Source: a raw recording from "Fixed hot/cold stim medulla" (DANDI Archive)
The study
The authors ask how neurons of the medulla represent hot and cold. Live larval zebrafish are imaged while the water flowing past them is warmed and cooled; optical planes are recorded one after another, each during its own run of the temperature sequence.

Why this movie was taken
It is one plane (index 3) of fish 85, 6 days old, nac -/-; Elavl3-H2B:GCaMP6s, one recording of many and not chosen for its content. The indicator sits in neuronal nuclei: each small spot is a nucleus, brighter when its neuron is active. One grey panel, 171 frames, 0-1068 s, each a 6.3 s average of 15 raw frames, so fast events are blurred. Pixels 0.893 µm. Approximate temperatures: about 25 °C at start; 18.7 by 78 s; 25 at 102-138 s; 30.9 at 162 s; 28.8 at 195 s; 34 at 216-226 s; 32.3 at 253-319 s; 18 at 411-498 s; 25 at 542-627 s; 32 at 658-735 s; 25 at 808-865 s; 18 at 920-970 s; 29 at 1006-1020 s; 25.3 at 1051 s; 29.8 at the end. No motion or bleaching correction; fine speckle is photon noise, focus may drift, orientation may be rotated or mirrored, and neighbouring regions may be included.

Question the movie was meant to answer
Does nuclear fluorescence in this plane change with water temperature or its changes, and if so when and where?

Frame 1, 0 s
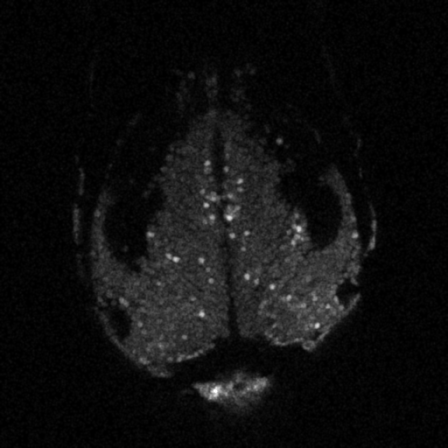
This plane probably cuts the dorsal hindbrain, broad at its rostral end and tapering toward the caudal medulla. Deeper planes of this fish share its outline, and they match those of another larva, in which the same tissue narrows caudally into medulla and spinal cord. The two halves meet at the midline. Packed neurons surround two nearly dark side pockets, probably neuropil such as the crista cerebellaris, where axons of cerebellar granule cells meet crest-cell dendrites (PMC4599943) and few nuclei carry the label. The broad rostral part may include cerebellum. The separate bright midline patch across the rostral gap is cerebellum or midbrain; this plane alone cannot say which.

In larval zebrafish, trigeminal and other somatosensory neurons detect skin temperature and excite hindbrain circuits, which transform it into signals for level, warming or cooling and steer swimming, so thermal signals could arrive here fairly directly. When a neuron fires, calcium enters and reaches its nucleus, where H2B-GCaMP6s brightens and then fades over seconds.

At about 25 °C, before the first cooling, most nuclei are uniformly dim, with scattered bright ones beside the midline, in a cluster bordering one neuropil, and in the rostral part. These neurons may be active, or simply express more indicator; one frame cannot separate the two, so this serves as the baseline.

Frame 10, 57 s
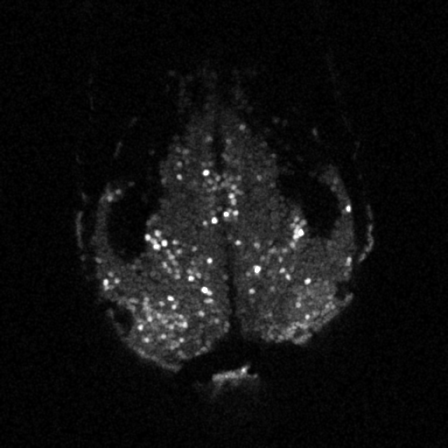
A scattered subset of hindbrain neurons becomes active as the water cools from 24.7 °C at 26 s to about 21 °C at 57 s. The same nuclei are dimmer at 19-25 s, begin brightening by about 38 s and rise most steeply from 50 to 57 s, at about 22-21 °C. They include clusters at the inner edge of both neuropils, rows of cells running from there toward the midline, and a dense rostral group that is much stronger in one half. Most neighbours stay dim, and the brain's depth is nearly steady from 25 to 57 s, so this is selective calcium entry, not a focus change or a general effect of cold on GCaMP.

Cold-driven input from skin sensory neurons could be recruiting them, but spontaneous firing or swimming could do the same. A briefer, weaker rostral flare at 6-13 s is less secure, because the brain was still changing depth. Repeated coolings must decide. The first frame is a poor cell-by-cell baseline for the same reason: the depth shifted until about 19 s, which also explains the shrunken rostral midline patch.

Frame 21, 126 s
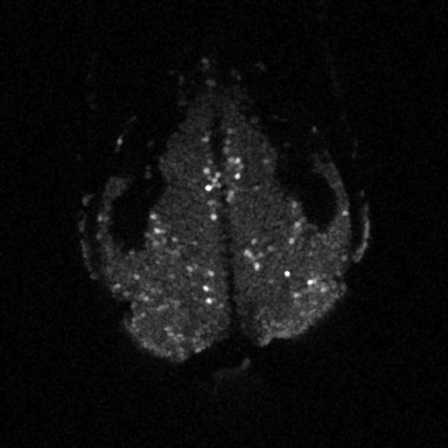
Hindbrain activity spreads as the water reaches its coldest, peaks at 75 s near 19 °C, then subsides during rewarming, which starts at 78 s. Between 57 and 75 s more neurons join, most strongly in the rostral group of the half that led earlier. The opposite rostral group is strongest at about 75-88 s and outlasts the first, so its earlier weakness was partly a delay rather than a lasting difference between sides. Midline neurons and the rows beside the neuropils are also strong near 75-82 s.

By 101 s, with the water near 25 °C, most of these nuclei have dimmed. The brain also changes depth: the rostral midline patch grows from about 69 to 88 s and shrinks again by 107 s, so the fall mixes reduced firing and calcium clearance with a change of cells in view. The staggered timing suggests recruited groups rather than one shared cold signal.

Neurons along the lateral rostral edges of both halves brighten at 94-107 s, as the other groups fade, so rewarming may recruit a different set. The depth keeps shifting through 126 s, when the patch has nearly disappeared and the few bright nuclei beside the midline and in each half cannot all be matched to earlier cells.

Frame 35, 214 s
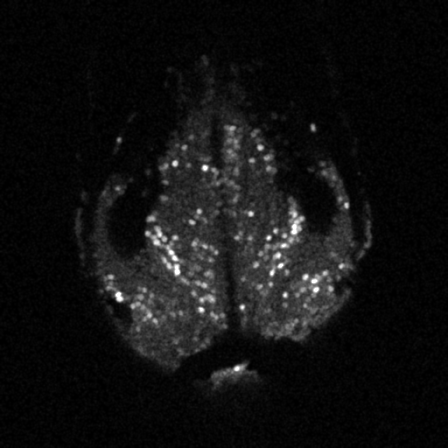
Hindbrain neurons burst once at a steady 25 °C and then flare during heating. At 132 s, before the heating starts, cells behind and lateral to the neuropils brighten in both halves for a single 6 s step and mostly fade by 138 s, while the depth barely changes; this is probably real, spontaneous or swimming-related firing.

From 151 s (about 28 °C), paired rows running from the inner edge of each neuropil toward the midline brighten. They weaken somewhat by 170 s, during a small cooling, and are stronger at 214 s, near 33 °C, when lateral rostral groups and more caudal cells join. Heating and cooling share the rows, but the dense rostral groups and midline neurons that were strong in the first cooling stay comparatively dim, so the two patterns differ.

Focus complicates this: the brain is at a different depth at 157, 170 and 214 s, when the rostral midline patch is large, than at 126, 138 and 182 s. Some nuclei therefore enter or leave the plane, perhaps because temperature moves the sample. However, 157, 170 and 214 s are roughly similar in depth, so the partial dip and recovery probably include real firing. Thermal input, arousal or swimming could drive it.

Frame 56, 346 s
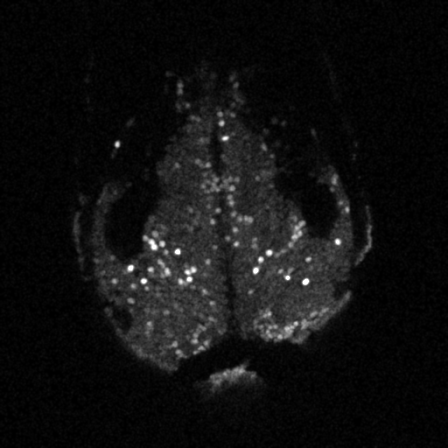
Hindbrain activity outlasts the heating but narrows on the warm plateau. It peaks at about 220 s, near 34 °C; then caudal neurons fade, and by 258 s the paired rows have weakened toward the midline, while the clusters beside the neuropils stay bright. This could be adaptation, or simply the end of a spontaneous or swimming-related burst. Some depth change occurs before about 245 s, but the brain is broadly steady from 258 to 320 s.

Near a steady 32.3 °C, lateral rostral neurons strengthen at 276 s and again at 295-302 s, so something besides water temperature is also shaping their firing. One rostral neuron stays bright in every view from 214 to 346 s, suggesting sustained firing or high indicator expression rather than a brief response to change.

At 327 s, soon after cooling starts at 319 s, row neurons in both halves brighten briefly. By 346 s, at about 30 °C, many have dimmed, leaving sparse, very bright cells and an active rostral rim. Clearer caudal clusters show a slight focus shift at 346 s.

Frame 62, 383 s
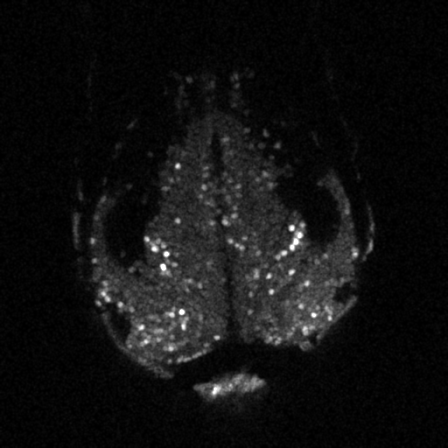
Cooling within the warm-to-mild range recruits few extra neurons: as the water falls from about 30 °C at 346 s to 23 °C at 383 s, the total extent of bright nuclei stays almost the same while its location moves from the inner rows into the rostral hindbrain. Many sparse bright neurons between the neuropils and the midline dim by 364 s, and the medial rostral rim of one half fades more slowly. In the opposite rostral half, a few neurons appear at 358-364 s and a dense group builds through 383 s, while lateral rostral neurons brighten in both halves.

The brain sinks or tilts through the focal plane mainly before 377 s, as the changing caudal clusters and growing rostral midline patch show, so many early losses and gains are different cells. The outline is steadier from 371 to 383 s, so the later rostral rise probably includes real calcium entry.

Clusters beside both neuropils remain active, and one strengthens. Rostral recruitment resembles the start of the first cooling, and it comes only as the water nears the low twenties, although the temperature has been falling for a minute. That fits a drive from low temperature better than from cooling itself, but a delay, arousal or swimming remains possible.

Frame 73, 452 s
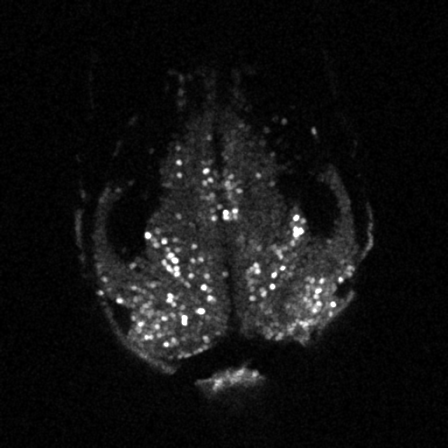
Hindbrain neurons are recruited widely as the water falls below about 22 °C and reaches 18.5 °C, and the activity begins to subside while the cold holds. The extent of bright nuclei roughly triples from 383 to 427 s. Rows extending from the clusters beside both neuropils toward the midline begin to brighten by about 390-396 s and are strong at 408-427 s, with rostral neurons in both halves. Midline neurons near the neuropil level build more slowly and are still rising at 452 s. By then the rows and medial neurons of one half have weakened, while its lateral rostral group stays active.

The brain's depth is nearly steady from 390 to 427 s and most neighbouring nuclei stay dim, so selective calcium entry explains the rise better than focus. A clear shift from 434 to 452 s, when the rostral midline patch shrinks, may account for part of the late losses.

This closely repeats the rows, midline and rostral recruitment of the first cooling, which also took hold at about 22-21 °C, strengthening a link to temperature. The same steady cooling recruited few neurons while the water was still above 23 °C, so low temperature is a likelier drive than cooling rate alone. The early decline in steady cold suggests adaptation, but persistent neurons could reflect sustained firing or calcium clearance slowed by cold.

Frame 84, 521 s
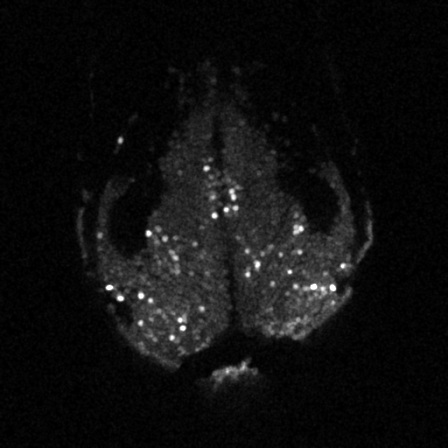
Hindbrain neurons adapt only partly to steady cold. The rows and rostral groups dim markedly from 452 to 477 s while the water stays near 18 °C; some depth change continues early in this interval, but from 477 to 509 s the brain is steady and the decline goes on slowly, supporting a real fall in firing and calcium.

Much of the response nevertheless remains. At 478-496 s the brain lies at almost the depth it had at 13-31 s, near 25 °C, and about a quarter of nuclear positions are brighter than they were then, with none dimmer. Midline neurons and the clusters beside the neuropils are the most persistent and stay bright to 509 s. Cold-slowed calcium clearance alone cannot readily explain this, since other neurons dim in the same cold, so sustained, cold-related firing is likelier. The lateral rostral group of one half recovers partly from 484 s, before rewarming begins at 498 s, which hints at spontaneous or swimming-related input.

From 515 to 521 s, as the water warms to about 22 °C, the neuropil clusters weaken and lateral rostral neurons in both halves become very bright. Similar lateral neurons brightened during the first rewarming, so warming may recruit them, although a small focus shift may bring some newly into view.

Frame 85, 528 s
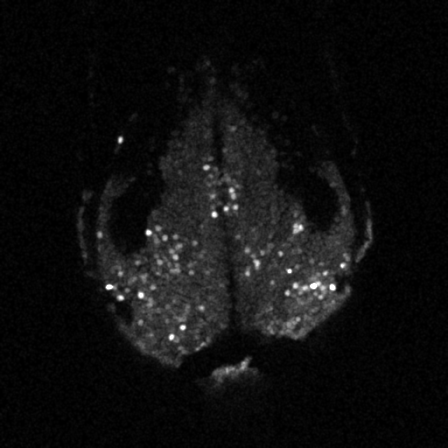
Hindbrain neurons trade places during rewarming, at about 22-23 °C, with little net recruitment. In one half, dim neurons brighten along the row from the neuropil cluster toward the midline, and others appear faintly in its lateral part. In the opposite half, the very bright lateral rostral neurons persist and several neighbours join them, while that half's row stays much the same or dims slightly. About as many neurons dim as brighten, mainly cold-recruited rostral and midline cells, so overall activity falls slightly.

The brain's outline barely moves, so calcium entry and clearance explain most of these changes better than focus. That also makes the lateral rostral brightening at 521 s more likely real.

The mixture fits cold-driven neurons falling silent while warming recruits others, as in the first rewarming, but a single 6 s step leaves a spontaneous assembly possible.

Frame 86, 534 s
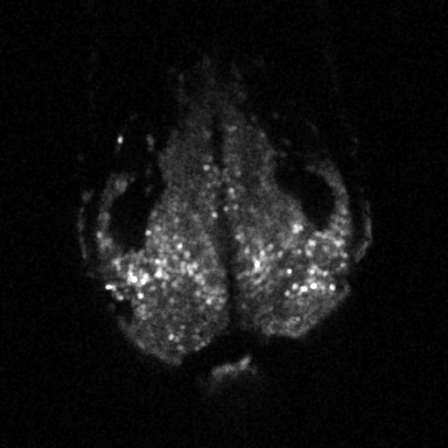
A broad band of hindbrain neurons fires almost together in both halves within one 6 s step, late in the rewarming, at about 24 °C. The band runs from the lateral hindbrain behind each neuropil to near the midline, and cells along the neuropil's outer edge also brighten. The far rostral part stays mostly dim and a few of its bright neurons fade, so the recruitment is regional.

The brain also moves: its structure changes much more in this step than in the steps before, part of the band is blurred, the midline neurons dim together and small spots appear beside the caudal brain. A shift in depth therefore adds or removes some cells. Several already bright lateral rostral neurons stay in place, so much of the band is still probably calcium entry.

Movement and synchrony together suggest a swim or struggle with a shared motor or arousal drive, perhaps triggered by warming, although behaviour is not recorded and a spontaneous burst remains possible. The one-sided row gain at 528 s may have been an early phase of it.

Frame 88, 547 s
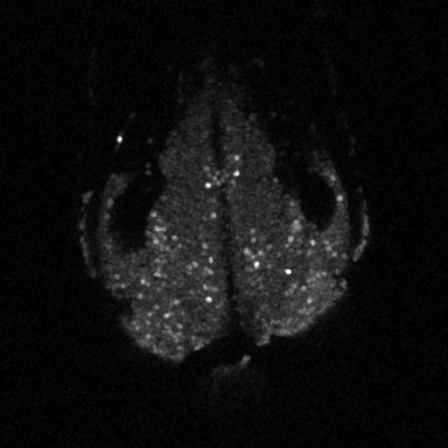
Recruitment in this plane peaks at the end of rewarming and then collapses as the water reaches about 25 °C. By 540 s, activity has moved from the lateral band toward the midline. In one half the medial end of the row is now brightest, while the far lateral neurons that led at 534 s fade. Many caudal neurons and cells bordering both neuropils also join, yet the far rostral hindbrain stays dim, suggesting a travelling, shared drive such as arousal or swimming rather than a thermal effect on GCaMP everywhere.

By 547 s most of these nuclei are dim. A neuropil cluster and a few bright neurons in one half persist in place, so part of the fall is probably real. However, losing so many nuclei in 6 s is fast for nuclear GCaMP6s, and the shrinking rostral midline patch and newly resolved rostral and midline cells show a large depth change too.

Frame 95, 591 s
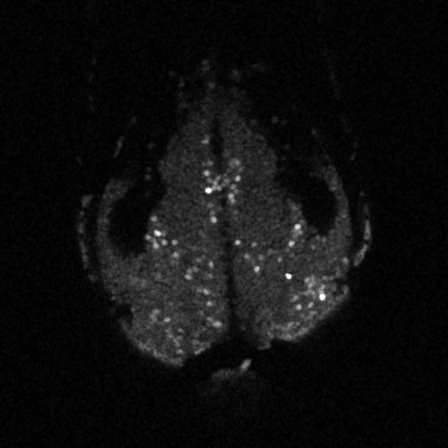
Hindbrain neurons stage a smaller burst while the water is held near 25 °C, so some two-sided recruitment does not need a change in temperature. Activity thins further after 547 s, leaving the neuropil clusters, the midline group and a few isolated neurons at 553-565 s. By 578 s rows and medial cells in both halves brighten. At 584 s they peak, at about a quarter of the extent of the rewarming burst, joined strongly by lateral rostral neurons in one half. By 591 s the rows and medial cells have largely faded, but part of that lateral rostral group stays bright, as does the midline group.

The brain changes depth between 565 and 584 s, so some cells that appear then are newly in view. From 584 to 591 s it is nearly steady, so the fading reflects falling calcium, and the staggered timing across regions also argues for real firing. Spontaneous assemblies or swimming could explain it, though a delayed after-effect of warming is possible.

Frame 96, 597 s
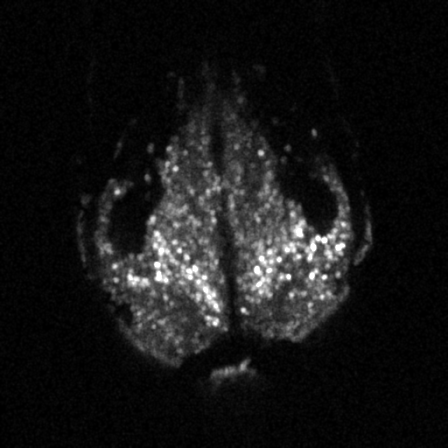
A broad band of hindbrain neurons fires almost together in both halves within one 6 s step, while the water is held near 25 °C, in the strongest burst so far: the extent of bright nuclei rises more than tenfold. It runs from the lateral hindbrain behind each neuropil, through the neuropil clusters, to near the midline; caudal cells and cells outside the neuropils brighten more weakly, and the far rostral part stays comparatively dim. This closely repeats the 534-540 s burst, and differs more from the cold pattern, so no programmed temperature change is needed to trigger it.

Small spots appear beside the caudal brain, as at 534 s, while the rostral midline patch sharpens and the lateral rostral group loses its brightest cell. The brain has shifted in depth, so some gains and losses are different nuclei. Still, several landmark neurons hold their places, so probably much of the band is real calcium entry.

Band and shift recurring together favour a swim or struggle with a shared arousal or motor drive, but no behaviour is recorded here. Two other planes of this fish, recorded in separate runs, also burst at 591-597 s, so an unrecorded event at this point of the sequence is possible; a third plane and another larva did not, which leaves chance open.

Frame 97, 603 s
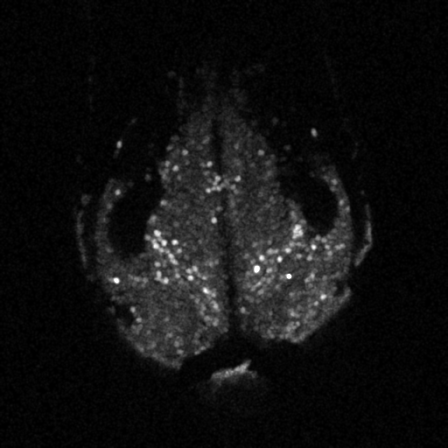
The broad hindbrain band collapses within one 6 s step while the water stays near 25 °C, so temperature does not readily explain its end any more than its start. The medial end of one row and the lateral hindbrain behind the opposite neuropil dim most, and the diffuse glow of caudal cells falls too. Both neuropil clusters, much of one row and several isolated bright neurons remain in place. Some medial row cells are dimmer at the same positions, as expected if firing stops and nuclear calcium clears.

The loss is nevertheless fast for nuclear GCaMP6s. The midline group becomes distinct again, but the brain does not return exactly to where it lay before the burst: the rostral midline patch stays larger, and its structure matches 591 s only moderately. Displacement therefore contributed to the band and to its loss. A brief swim with a short shared burst could explain both, but behaviour is not recorded. One lateral neuron in the half opposite the lateral rostral group brightens sharply, through firing or a focus change.

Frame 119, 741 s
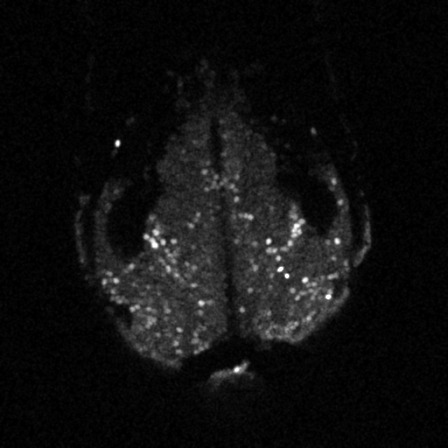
Hindbrain neurons answer a second heating with a two-sided response that peaks as the water reaches 32 °C, then settle into a narrower, shifting but still raised pattern on the warm plateau. At 628 s, near 25 °C, the rows are quiet and mainly the neuropil clusters and midline group persist. Lateral rostral neurons lead at 641 s (28 °C), and by 647 s rows, medial and caudal cells brighten in both halves. The brain moves in that step, so displacement may contribute. The response peaks at about 660 s.

From 672 s, near a steady 32 °C, the medial and caudal cells fade while the neuropil clusters stay bright. A lateral rostral group peaks first in one half, then one in the other by 697 s; the rows partly recover by 716 s and weaken by 741 s as rostral rim cells join.

The outline is steady after 672 s, so this turnover probably reflects real firing. At nearly the same depth, bright nuclei cover about twice the area at 697-729 s as at 609-628 s, near 25 °C, and more positions are brighter in the warmth than dimmer. One neuron that turns on by 672 s stays bright to 741 s, making it a candidate for warm-level coding. The repeat supports a heating response, but the 25 °C bursts show that recruitment is not specific to it.

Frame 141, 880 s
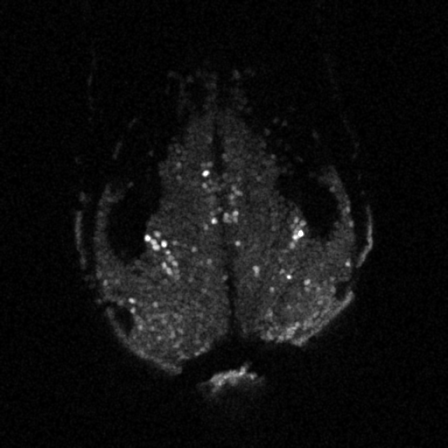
Hindbrain activity falls back to its sparse resting pattern as the water cools from about 32 °C at 735 s to 25 °C at 808 s, so cooling by itself does not recruit these neurons in this range. At 766 s rows and medial neurons are still recruited in both halves, and by 785 s they are thinning while the outline holds, so firing probably declines. By 810 s the rostral midline patch has enlarged and the brain has changed depth, so the remaining losses cannot all be read as silence.

At 817-836 s the brain lies close to the depth it had at 82 and 427-434 s in the two earlier colds, yet bright nuclei cover only about a fifth of the area they did then. The earlier cold recruitment was therefore not simply a depth effect: at a steady 25 °C these levels are mostly quiet, apart from the neuropil clusters, part of one row and a few rostral neurons.

The midline group becomes clearer by 854 s as the depth drifts on, so much of that rise may be a change of view; cooling starts only at 865 s and cannot have begun it. By 880 s, at about 23 °C, midline neurons and one neuropil cluster brighten a little more.

Several isolated warm-plateau neurons remain bright to 785 s. They dim or leave the plane afterwards, so whether they signal warm level cannot be settled.

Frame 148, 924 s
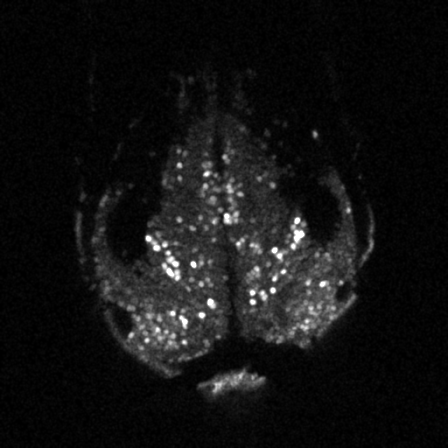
Cooling toward 18 °C recruits hindbrain neurons widely for a third time, in a build-up lasting over 30 s that again takes hold at about 22 °C. The rostral group of one half starts to brighten by 886-892 s and is dense by 905 s. Medial and rostral cells near the midline join at 911 s, caudal neurons and the opposite half's row follow by 917 s, and that half's rostral group spreads by 924 s. Its lateral cells behind the neuropil flare at 917 s and mostly dim by 924 s.

The outline holds through 924 s and most nuclei stay dim, so selective calcium entry explains the rise. Nearly the same depth at 829 s, near 25 °C, showed only about a quarter as much bright nuclear area. The midline group strengthens and there is no sudden displacement, unlike in the abrupt bursts at 534 and 597 s.

Recruitment has now come late in all three coolings that reached the cold range, at similar temperatures, but not in the cooling from 32 to 25 °C. Cold-related sensory input to hindbrain circuits is therefore a likely drive; arousal could add to it, and slower clearance in cold may help calcium accumulate.

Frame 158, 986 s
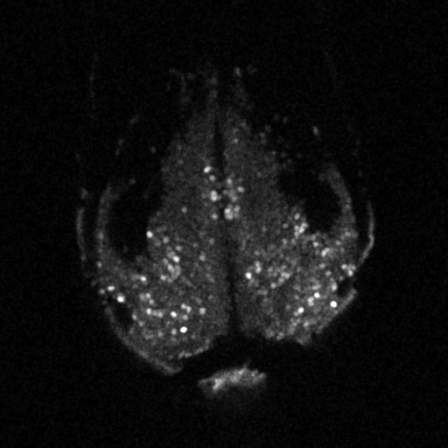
Cold recruitment peaks early in the 18 °C hold and then partly subsides, as it did in the second cooling, so partial adaptation is a recurring feature. Rostral neurons are strong in both halves at 930-942 s; cells along one medial rostral rim join by 955 s, and these groups dim by 967-974 s while the outline holds. The neuropil clusters persist and the midline neurons go on strengthening to 974 s. Many row cells also stay bright, though weaker. About twenty nuclear positions are brighter late in both this hold and the second one than they are near 25 °C at the same depth, which makes them candidates for a sustained cold signal.

Rewarming starts at 970 s. By 986 s, at about 22 °C, a diffuse band brightens behind one neuropil and lateral rostral neurons stand out in both halves, while the rows, midline and caudal cells dim. Lateral rostral neurons also brightened in the earlier rewarmings, supporting a warming response, but the brain starts to shift in depth, so some replaced cells may be newly in view. One far-lateral rostral neuron is already bright at 967 s, before rewarming, so warming did not start it.

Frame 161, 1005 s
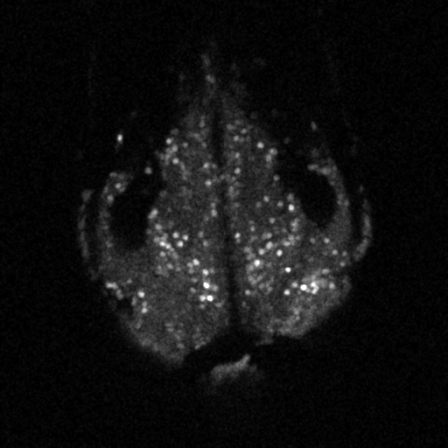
As the water warms from about 22 °C toward 28.5 °C, firing in the rostral hindbrain narrows to fewer, stronger lateral neurons while the midline group quiets. Behind one neuropil, the diffuse band gives way to discrete bright neurons, several brightening in place at 993-999 s. Rostral cells of the opposite half mostly dim, though one turns on at 993 s and stays bright. The brain drifts in depth between 986 and 999 s, so some of this is a change of cells in view, but the lateral neurons also brightened in earlier warmings. Warming therefore probably drives them while cold-recruited neurons fall silent; a spontaneous assembly could look the same.

At 1005 s, medial and caudal neurons appear bright in both halves, as in earlier heatings, but the brain is displaced more abruptly than at almost any other time: the rostral midline patch shrinks, the neuropils change shape and the rostral rim moves inward. Many of these are probably different nuclei. The view resembles the burst at 540 s in depth and in pattern, so a swim with a shared burst is possible, but the spread is weak evidence for a heating response.

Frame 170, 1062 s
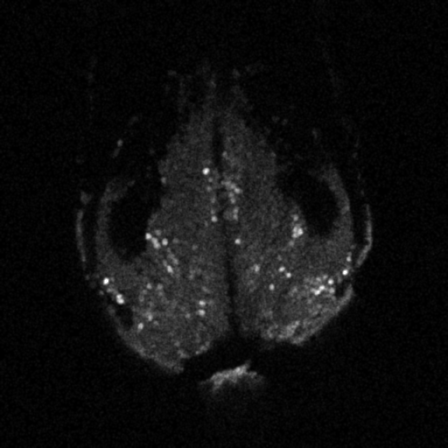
Hindbrain activity falls back quickly although the water is still near 29 °C. By 1018 s the caudal neurons and most medial row cells that were bright at 1005 s are dim, and the midline group is distinct again; by 1024 s the extent of bright nuclei has halved. This fits a brief burst plus displacement, as at 534 and 597 s, rather than coding of warm level, although the depth is also changing.

During cooling toward 25 °C, the rostral midline patch shrinks and a different depth comes into view; the patch is larger again by 1055 s. Even so, 1018 and 1055 s differ clearly in depth, so the thinning of the dense rostral group behind one neuropil cannot be read simply as reduced firing. At 1055 s the brain instead matches its position at 609-628 s, also near 25 °C, and activity is similarly sparse. This cooling stays above 25 °C and recruits few neurons, as the cooling from 32 to 25 °C did. A rostral pair beside the midline looks equally bright only at certain depths, so its changes are poor evidence of firing.

By 1062 s, during the last warming, at about 28 °C, lateral rostral neurons brighten in both halves, as in earlier warmings. Warming or arousal may recruit them, but a further small depth change, or spontaneous firing, could contribute.

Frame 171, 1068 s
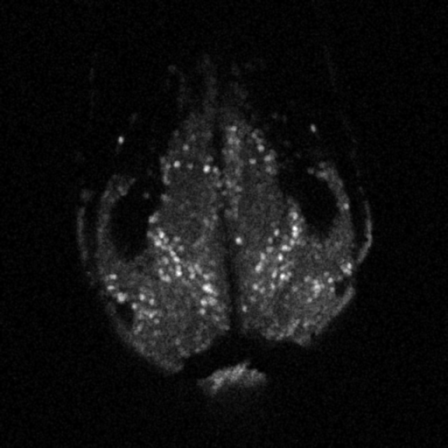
A two-sided burst sweeps through the hindbrain within one 6 s step as the last warming reaches about 29.8 °C. Rows from both neuropil clusters toward the midline, medial rostral cells and scattered caudal neurons brighten together, while some lateral rostral neurons that led at 1062 s dim.

Two bright neurons beside the midline hold their places, so much of the row gain is probably calcium entry. However, the midline group dims, spots beside the caudal brain brighten and the structure changes somewhat, the same displacement signs seen at 534 and 597 s, so some caudal and row cells may be newly in view. A swim or struggle evoked by warming could cause both. Three other planes of this fish, recorded in separate runs, also brighten at this point, so warming probably helps to trigger it.

The pattern resembles the heating response at 214 s more than the cold recruitment, which was gradual, spread to the rostral and midline groups and returned in every cooling below about 22 °C. Cold and heating thus engage partly different sets of neurons, while similar bursts at a steady 25 °C show that firing here is not driven by temperature alone. The recording ends before any decay can be judged.

